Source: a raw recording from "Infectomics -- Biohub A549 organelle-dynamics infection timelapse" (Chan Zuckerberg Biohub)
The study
A collection of live A549 human lung adenocarcinoma cells carrying fluorescent reporters, imaged over time on a combined label-free and light-sheet microscope, with or without virus, to record how cell structures behave during infection. With this marker there are 30 Zika fields in five wells and 6 uninfected fields in one well.

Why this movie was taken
It is one of the Zika fields (MOI 5), not chosen for what it shows, and may be uneventful. Left panel: fluorescence, green = G3BP1 (cytosolic; gathers in stress granules), magenta = pAL17, a viral infection reporter. The record does not explain pAL17; from general knowledge, such flavivirus sensors are anchored in the endoplasmic reticulum and move into the nucleus once cut by the viral protease. Right panel: label-free phase of the same field, one plane. 55 frames, 30 min apart, 3 to 30 h after infection (taking the archive's time as that of the first frame); 0.227 µm per pixel. Fluorescence is a projection that may miss part of the cells' depth, shown with gamma 0.7 and fixed contrast; the brightest parts can saturate. Bleaching, drift and focus are uncorrected. Fields of one well may overlap.

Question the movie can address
Do the distributions of G3BP1 and the reporter, and the cells' appearance, change over time after virus is added, and do cells differ?

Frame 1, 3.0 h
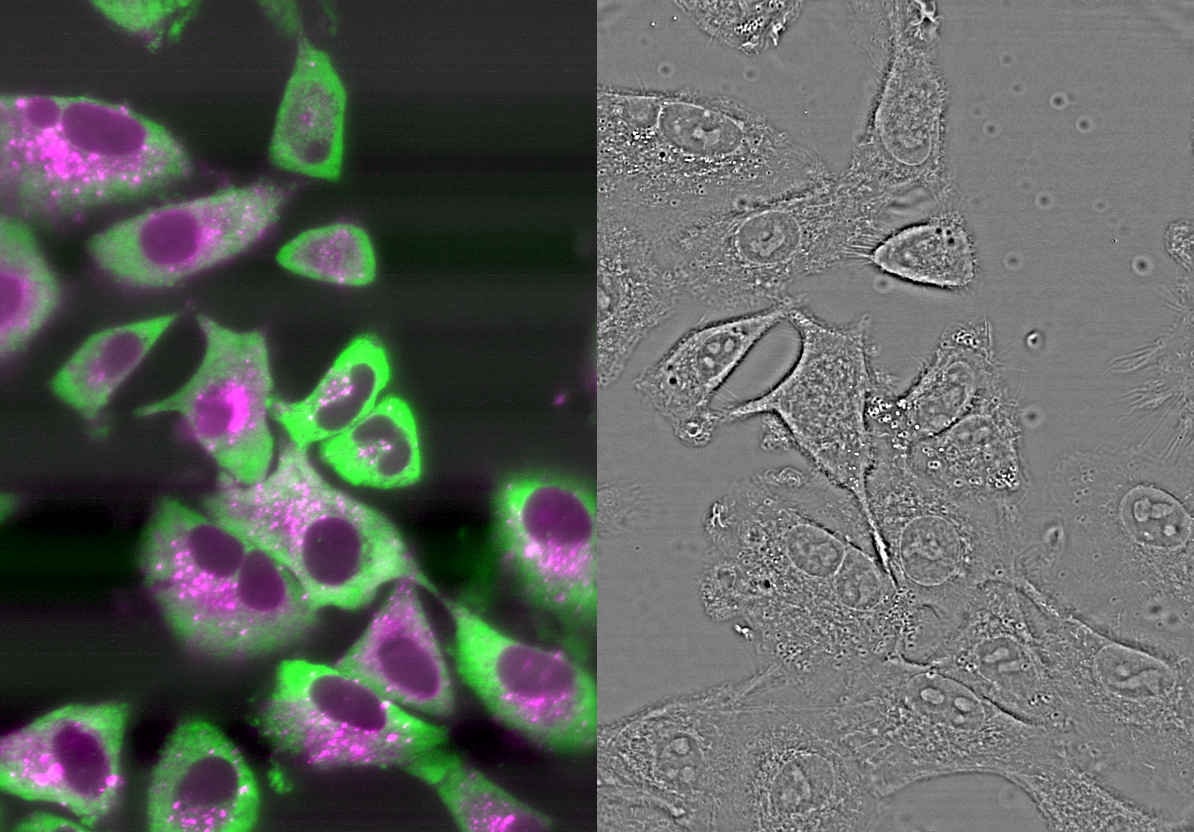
These A549 lung epithelial cells are at an early point after Zika was added, and nothing here yet marks any of them as infected. In other work, Zika enters by endocytosis and its RNA is translated at the endoplasmic reticulum, where the viral protease NS2B-NS3 cuts the polyprotein and replication compartments form. Double-stranded RNA can activate PKR, which stalls translation so that G3BP1 and untranslated mRNAs condense into stress granules, although Zika often suppresses this response. The two reporters therefore probe separate steps: G3BP1 the stress response, and pAL17, if it is a protease-cut sensor, viral protease activity.

For now, G3BP1 is spread through the cytosol and kept out of the nuclei, with no clear granules, so translation is probably not broadly stalled. pAL17 sits mainly in puncta beside the nucleus, and in one cell in a dense juxtanuclear crescent. The puncta look more like vesicles, perhaps lysosomes or Golgi-derived, than a smooth ER network. Nuclei already carry a faint, variable pAL17 signal, a baseline against which later import must be judged. Cells also differ in G3BP1 level, probably through expression and thickness. Phase shows mostly spread, attached cells with distinct nucleoli, and one cell seems to hold two nuclei.

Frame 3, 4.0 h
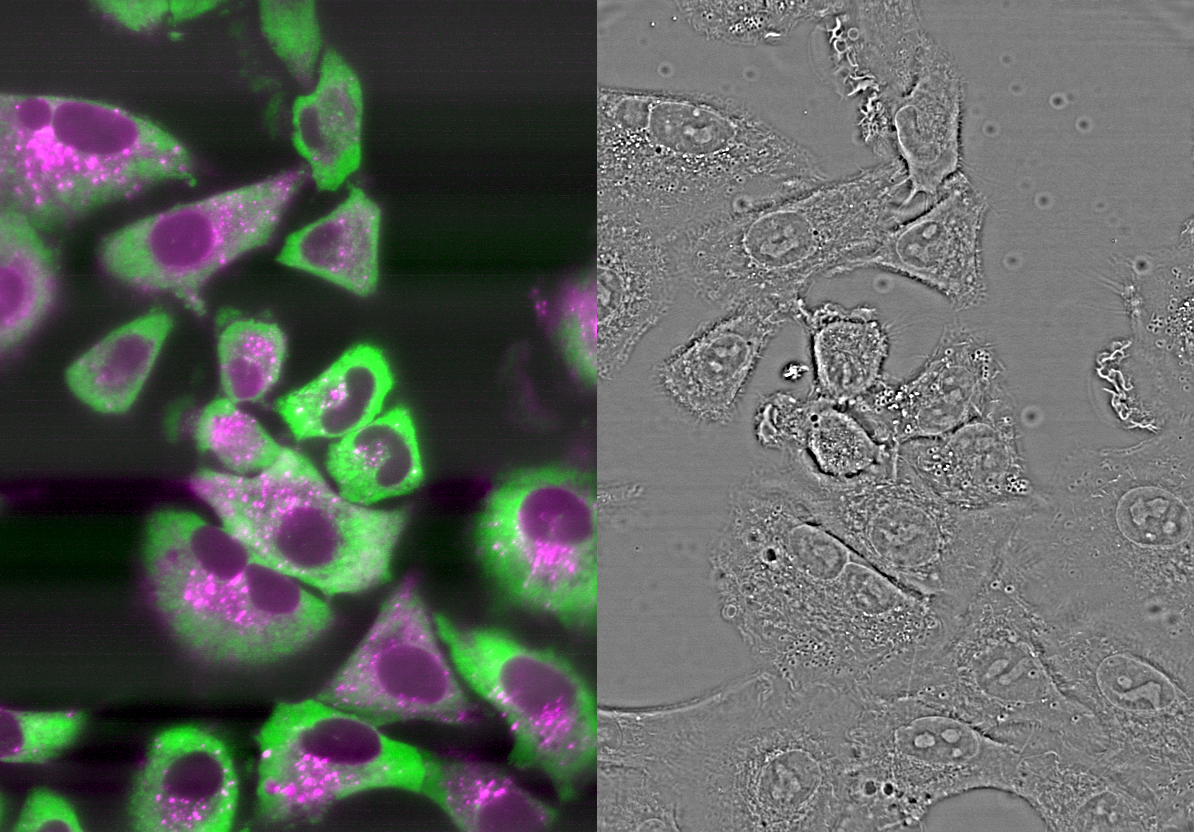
One cell has just divided: four hours after Zika was added, the cells are still cycling and moving, and they do not look shut down. The cell with the dense juxtanuclear pAL17 crescent had already pulled in to thin processes, and phase showed no distinct nucleoli in it, so it was probably entering mitosis. Half an hour later two small rounded cells lie in its place, still bristling with what are probably retraction fibres, and now both are enlarging and beginning to respread. At least one daughter has a re-formed nucleus that excludes G3BP1, with pAL17 puncta beside it. The crescent noted earlier is therefore better read as a pre-mitotic arrangement, perhaps of Golgi or endosomal membranes, scattered and shared out at division.

Elsewhere cells migrate and ruffle their edges. G3BP1 stays diffuse, including in the daughters, and nuclear pAL17 shows no consistent rise, so neither stress granules nor protease activity is evident yet.

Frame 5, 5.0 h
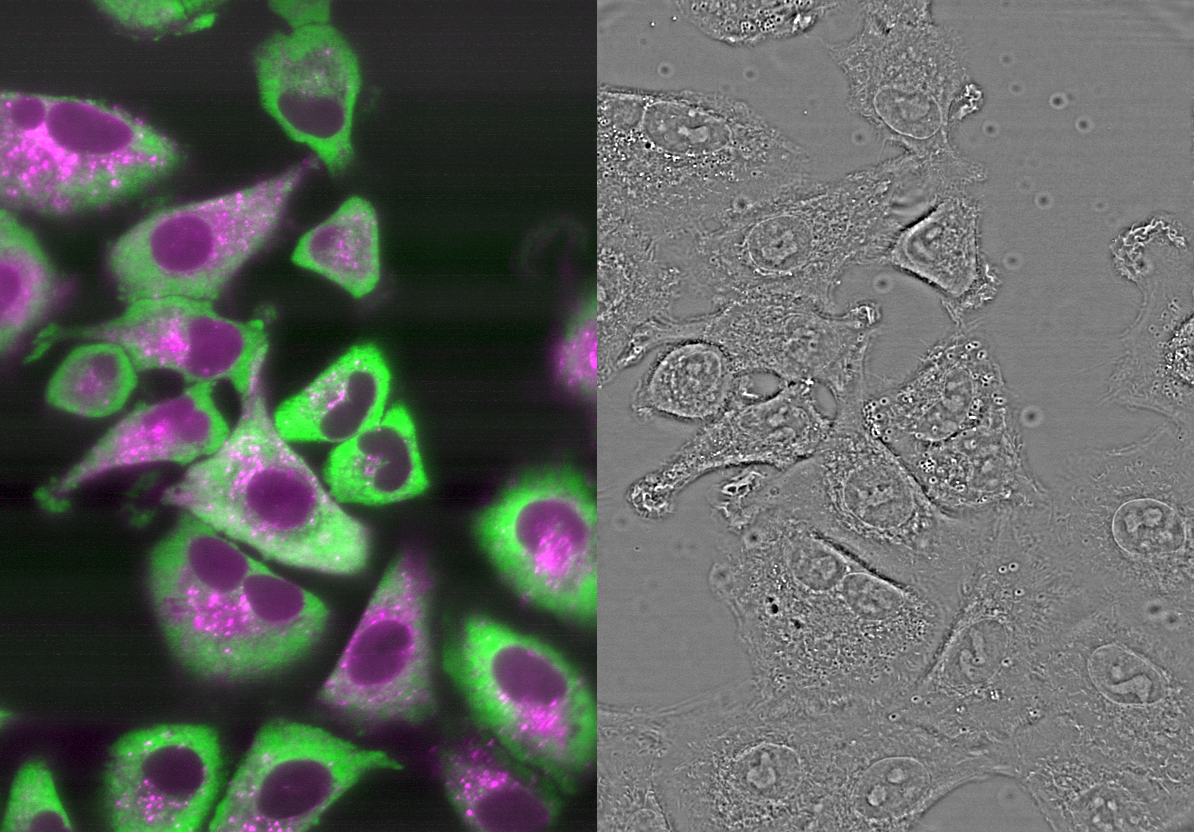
The two daughters are finishing their return to interphase: within an hour they go from rounded to spread and elongated, pushing ruffled edges in roughly opposite directions while thin strands still join them, either a remnant of the intercellular bridge or simple contacts. Both now have nuclei that exclude G3BP1, with pAL17 puncta regrouped beside them. That regrouping, like the puncta seated in the nuclear indentations of the neighbouring G3BP1-bright pair, suggests vesicles gathered around the centrosome, probably by dynein on rebuilt microtubules.

Other cells change shape individually. The small cell beside the daughters rounds up and becomes more refractile, which could be retraction or an approach to mitosis, while the uppermost cell spreads. The binucleate cell briefly held a G3BP1-excluding vacuole, perhaps a macropinosome, that has since gone.

G3BP1 remains diffuse and nuclear pAL17 shows no clear rise, so neither a stress-granule response nor protease activity is evident yet.

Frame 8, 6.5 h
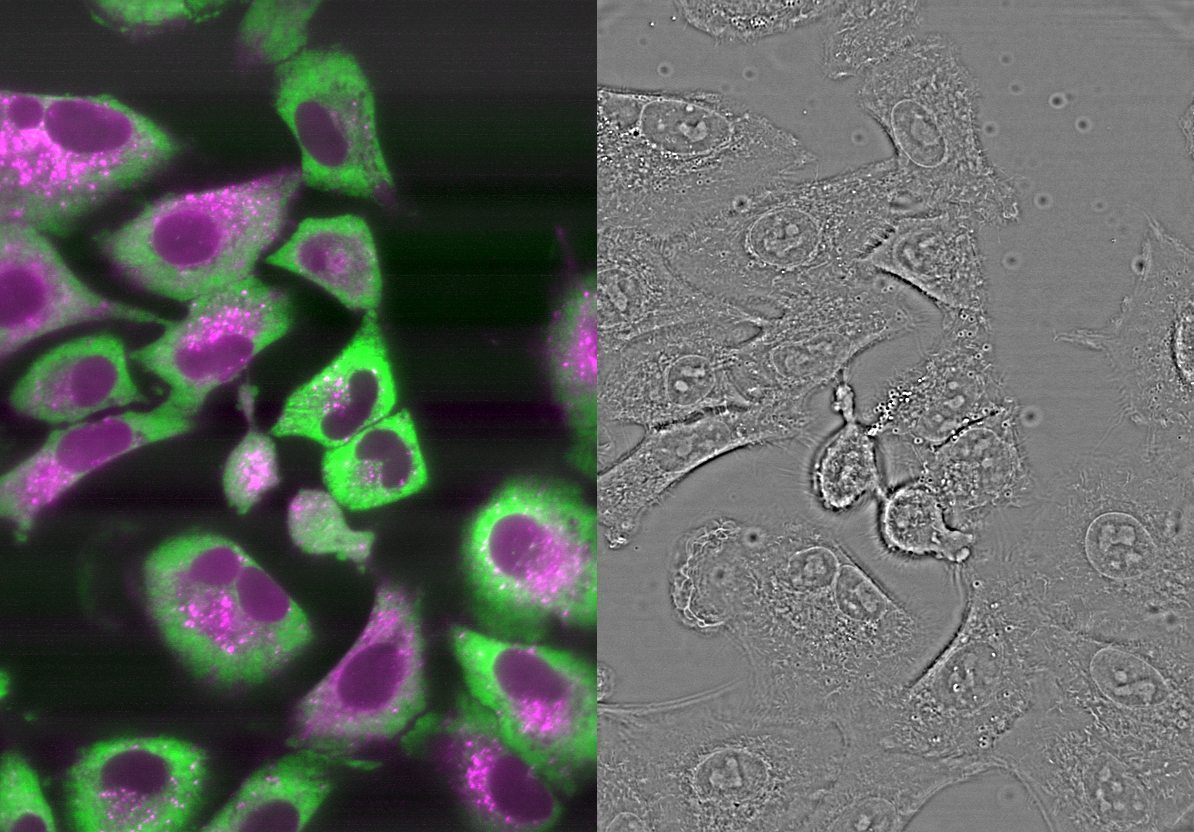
A second cell has divided, so six and a half hours into Zika exposure some cells still complete mitosis. The mother was the spread cell with the long upper process. At 6.0 h its pAL17 vesicles had clustered in a ring around, and partly over, a shrunken nuclear area that still largely excluded G3BP1, probably late prophase. Half an hour later two small, refractile daughters replace it, and one still trails a beaded process along the mother's former arm. This supports reading the earlier juxtanuclear crescent as a pre-mitotic arrangement. It also means that brief pAL17 signal over a nucleus is not import after protease cutting. The daughter with the trailing process shows more pAL17, from unequal sharing or its position in depth.

The small cell that had rounded beside the first daughters has flattened without dividing, so it was retracting, not entering mitosis. The binucleate cell pushes out a thin, ruffled lamellipodium. Elsewhere, G3BP1 remains diffuse and nuclear pAL17 shows no sustained rise.

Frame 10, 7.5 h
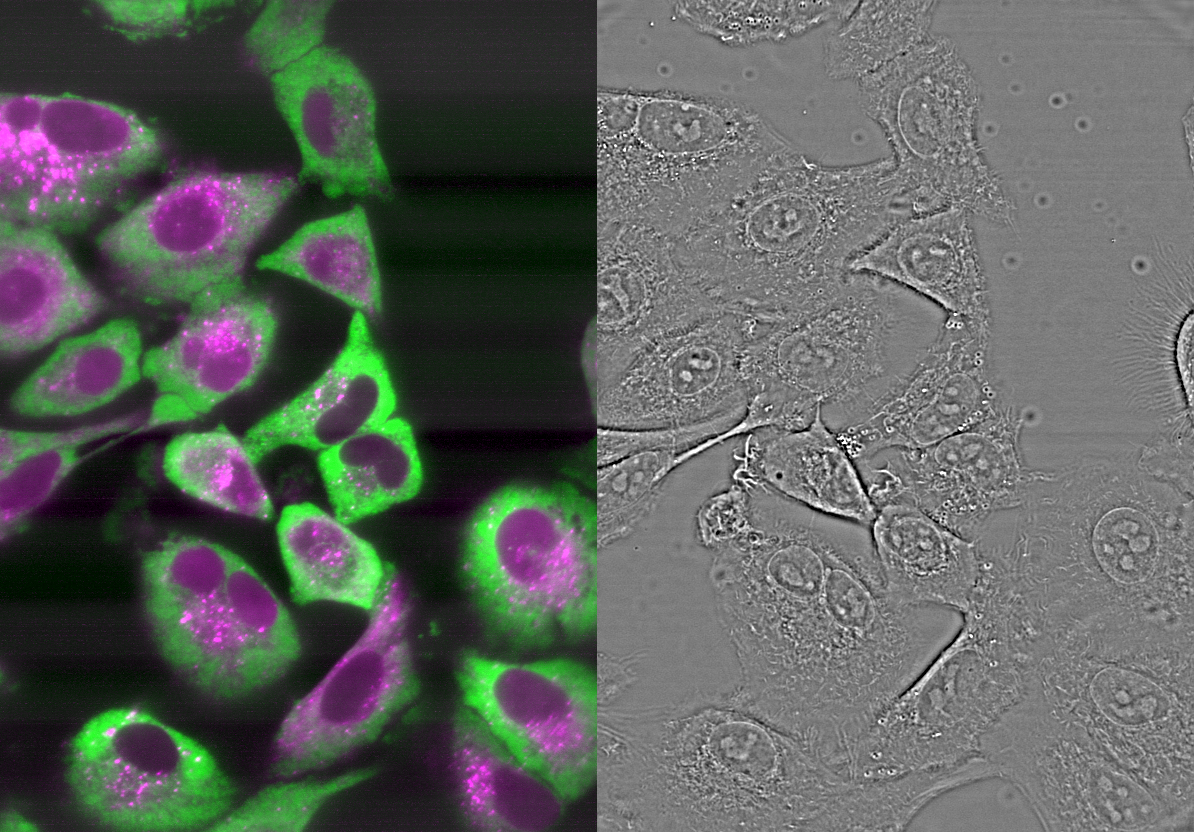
The second pair of daughters is rebuilding interphase architecture as quickly as the first did: within an hour both go from rounded to flattened, with nuclei that exclude G3BP1 and pAL17 vesicles regrouped beside or partly over them. The upper daughter first stretched along the mother's former arm, then withdrew that extension and became compact, suggesting that remaining adhesions guided its respreading. Their brighter G3BP1 signal may reflect their return into the imaged depth rather than new protein.

At the field's right edge, a spread cell rounds up and leaves radiating retraction fibres, probably entering mitosis. In the large cell of the upper cluster, pAL17 vesicles now ring the nucleus, as in the second mother before division, although its nucleoli remain distinct.

The binucleate cell's lamellipodium has collapsed into a ruffled remnant. The lower G3BP1-bright cell has pulled in and shows bright patches near its nucleus, but these overlap pAL17 puncta and thick cytosol, so they are not convincing stress granules. Nuclear pAL17 edges up in a few cells, by roughly 15 to 30% within the hour in the binucleate, oval and tall cells, while the lower G3BP1-bright cell's nucleus stays dark. That could be the start of protease-driven import, but it is still small enough for shape or depth to explain.

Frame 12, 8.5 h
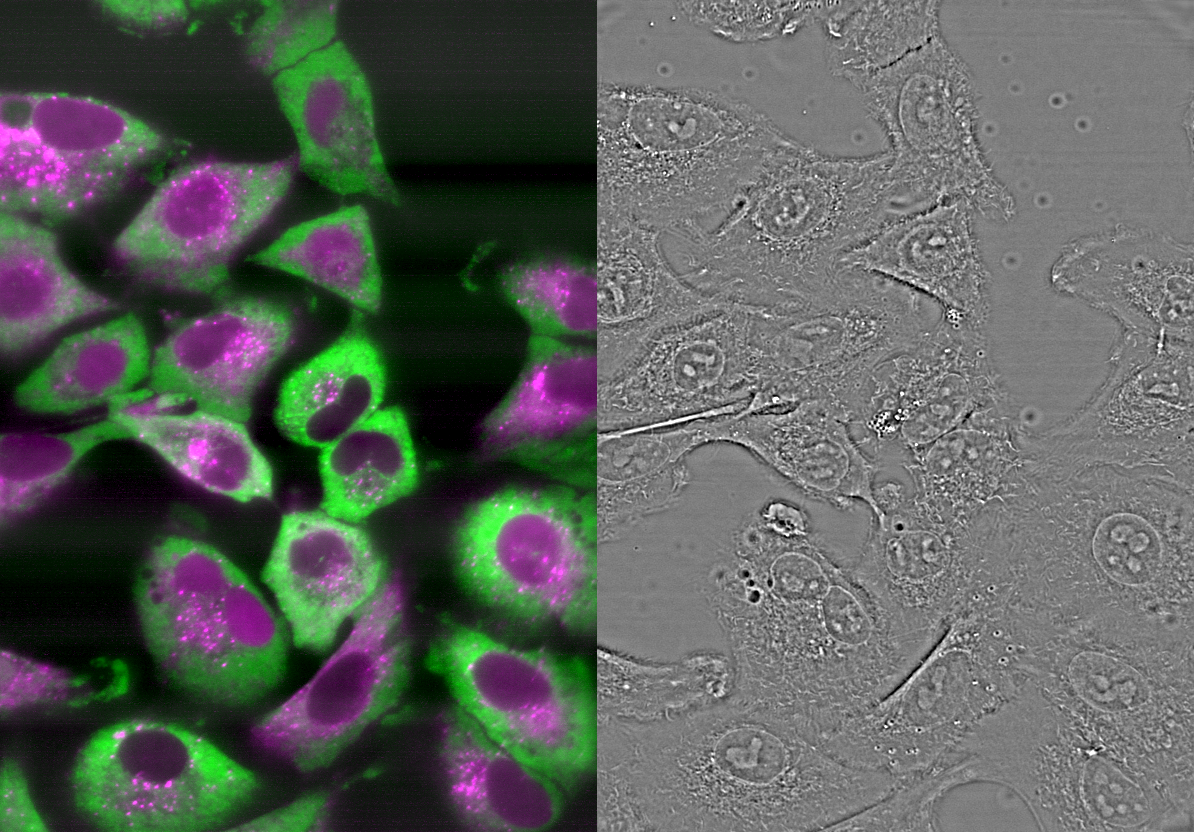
Nuclear pAL17 now rises clearly in some cells, the first sign in this field that the reporter may be responding. In the binucleate cell it climbs about one and a half fold within the hour, to nearly twice its level at 3.0 h, while G3BP1 signal over the same nucleus falls, so overlying cytosol does not explain it. The oval and tall cells brighten more slowly, and the lower G3BP1-bright cell's nucleus stays dark. If pAL17 is a protease-cut sensor, this is viral protease activity starting in individual cells.

A third division has also finished. The cell that rounded at the field's edge was indeed entering mitosis, and within half an hour it gives two daughters with ruffling margins. By 8.5 h both have flattened, pAL17 vesicles lie beside their nuclei, and a small refractile bar between them is probably a midbody. The second pair of daughters pulls apart, drawing out a thin strand that is probably the intercellular bridge or an adhesion remnant. The large upper-cluster cell has kept its pAL17 ring and nucleoli without dividing, so a ring alone does not predict mitosis.

The binucleate cell gains several G3BP1-excluding vacuoles near its ruffled remnant, probably macropinosomes. In the lower G3BP1-bright cell, the bright patches fade as it spreads, favouring thick cytosol over stress granules. G3BP1 stays diffuse.

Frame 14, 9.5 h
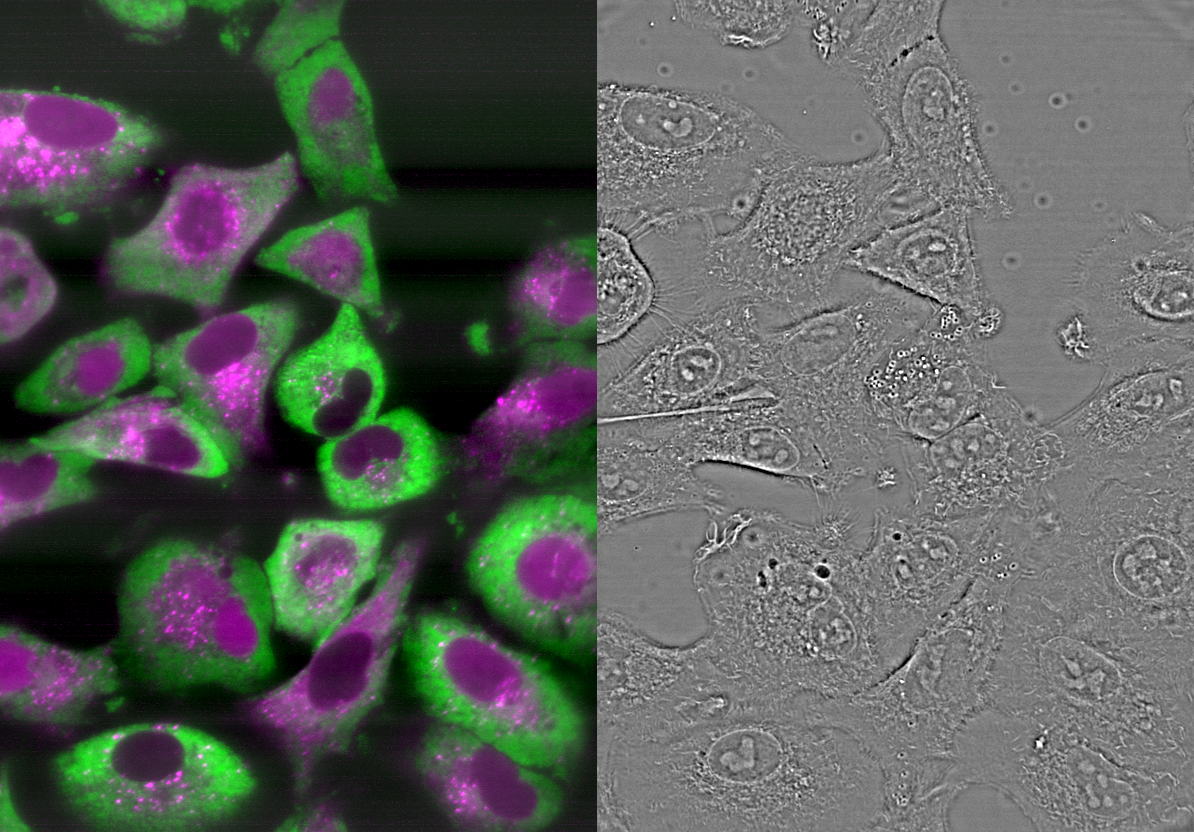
A fourth cell, at the left edge of the field, is now in mitosis. Within half an hour it changes from spread to rounded, leaving radiating retraction fibres, and its distinct nuclear pAL17 compartment gives way to a paler cytosol around a dark central zone. The nuclear envelope has probably broken down, releasing the baseline nuclear signal around condensed chromosomes.

The large upper-cluster cell may follow. Its pAL17 ring has tightened around a smaller nucleus, and its nucleoli, distinct at 9.0 h, are replaced by a granular texture. This suggests late prophase, although focus could contribute. Its earlier ring may therefore have been a slow approach to division.

The strand joining the second pair of daughters has parted, leaving a small pAL17-bearing fragment that may be a midbody remnant. In the binucleate cell, G3BP1-excluding vacuoles now lie nearer the nuclei, consistent with inward macropinosome transport.

Nuclear pAL17 holds its raised level in the binucleate cell and keeps climbing in the oval, tall and large upper-left cells, while the lower G3BP1-bright cell's nucleus stays dark. In uninfected fields nuclear signal drifts down over these hours, so this is probably protease-driven import, starting cell by cell. G3BP1 still forms no convincing granules, so the reporter responds before the stress response shows.

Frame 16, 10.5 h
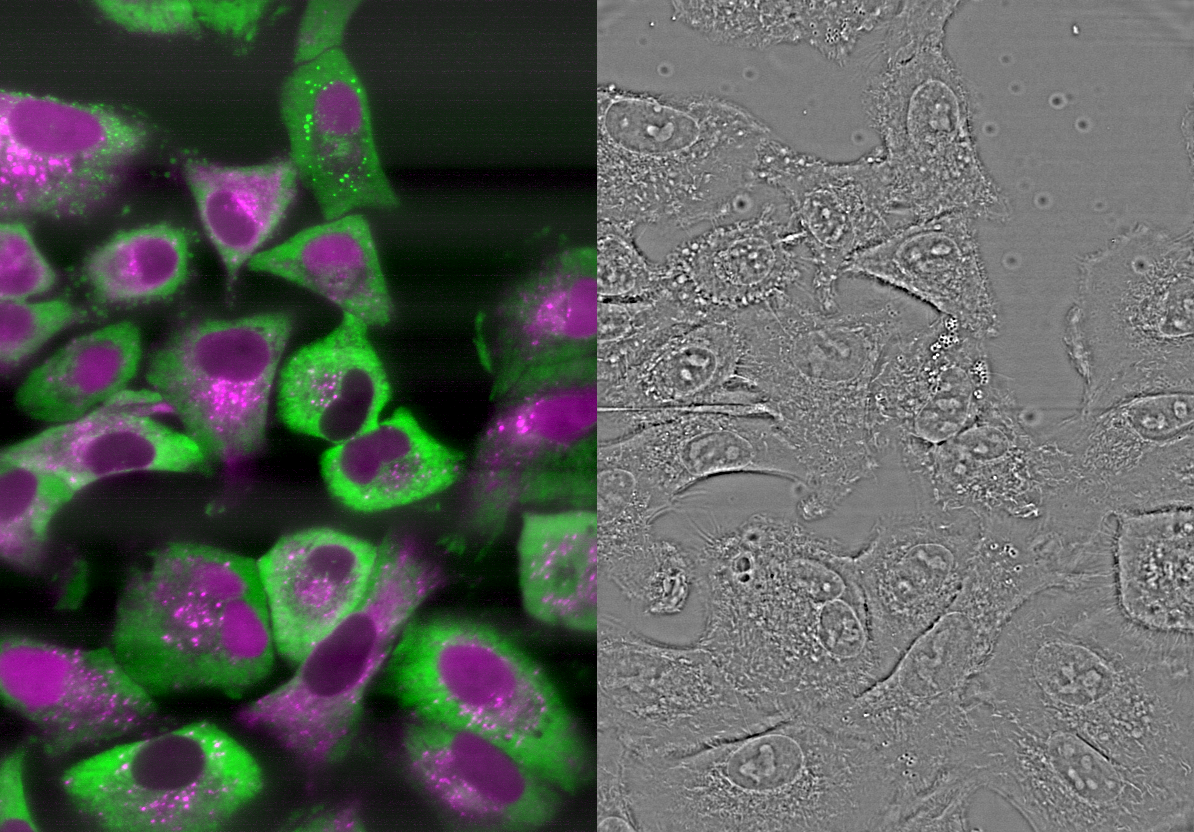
The first convincing G3BP1 granules in this field now appear, in two cells at once. In the tall cell near the top, G3BP1 was diffuse at 10.0 h, but half an hour later it has condensed into many bright cytoplasmic foci around the nucleus, with a dimmer cytosol between them; the large upper-left cell shows finer granules at the same moment. In both, nuclear pAL17 had been rising for two to four hours, to about double its 6.0 h level in the tall cell, so condensation probably follows viral protein synthesis. Zika double-stranded RNA activating PKR is a plausible trigger, through mRNA released from stalled ribosomes. Small G3BP1 bodies made by RNase L are an alternative, and double-stranded RNA makes A549 cells form these rather than classical stress granules (PMC7008361). The tall cell remains spread with distinct nucleoli. The binucleate cell, with a brighter pAL17 nucleus, keeps G3BP1 diffuse, so import alone does not set off granules.

Division continues alongside. The large upper-cluster cell did divide, confirming late prophase: two rounded daughters at 10.0 h have flattened by 10.5 h, with re-formed nuclei and pAL17 gathered beside them. The left-edge mitotic cell has also given two daughters. The G3BP1-bright cell at the right edge has contracted and lost its distinct nuclear pAL17 compartment, so it is probably entering mitosis.

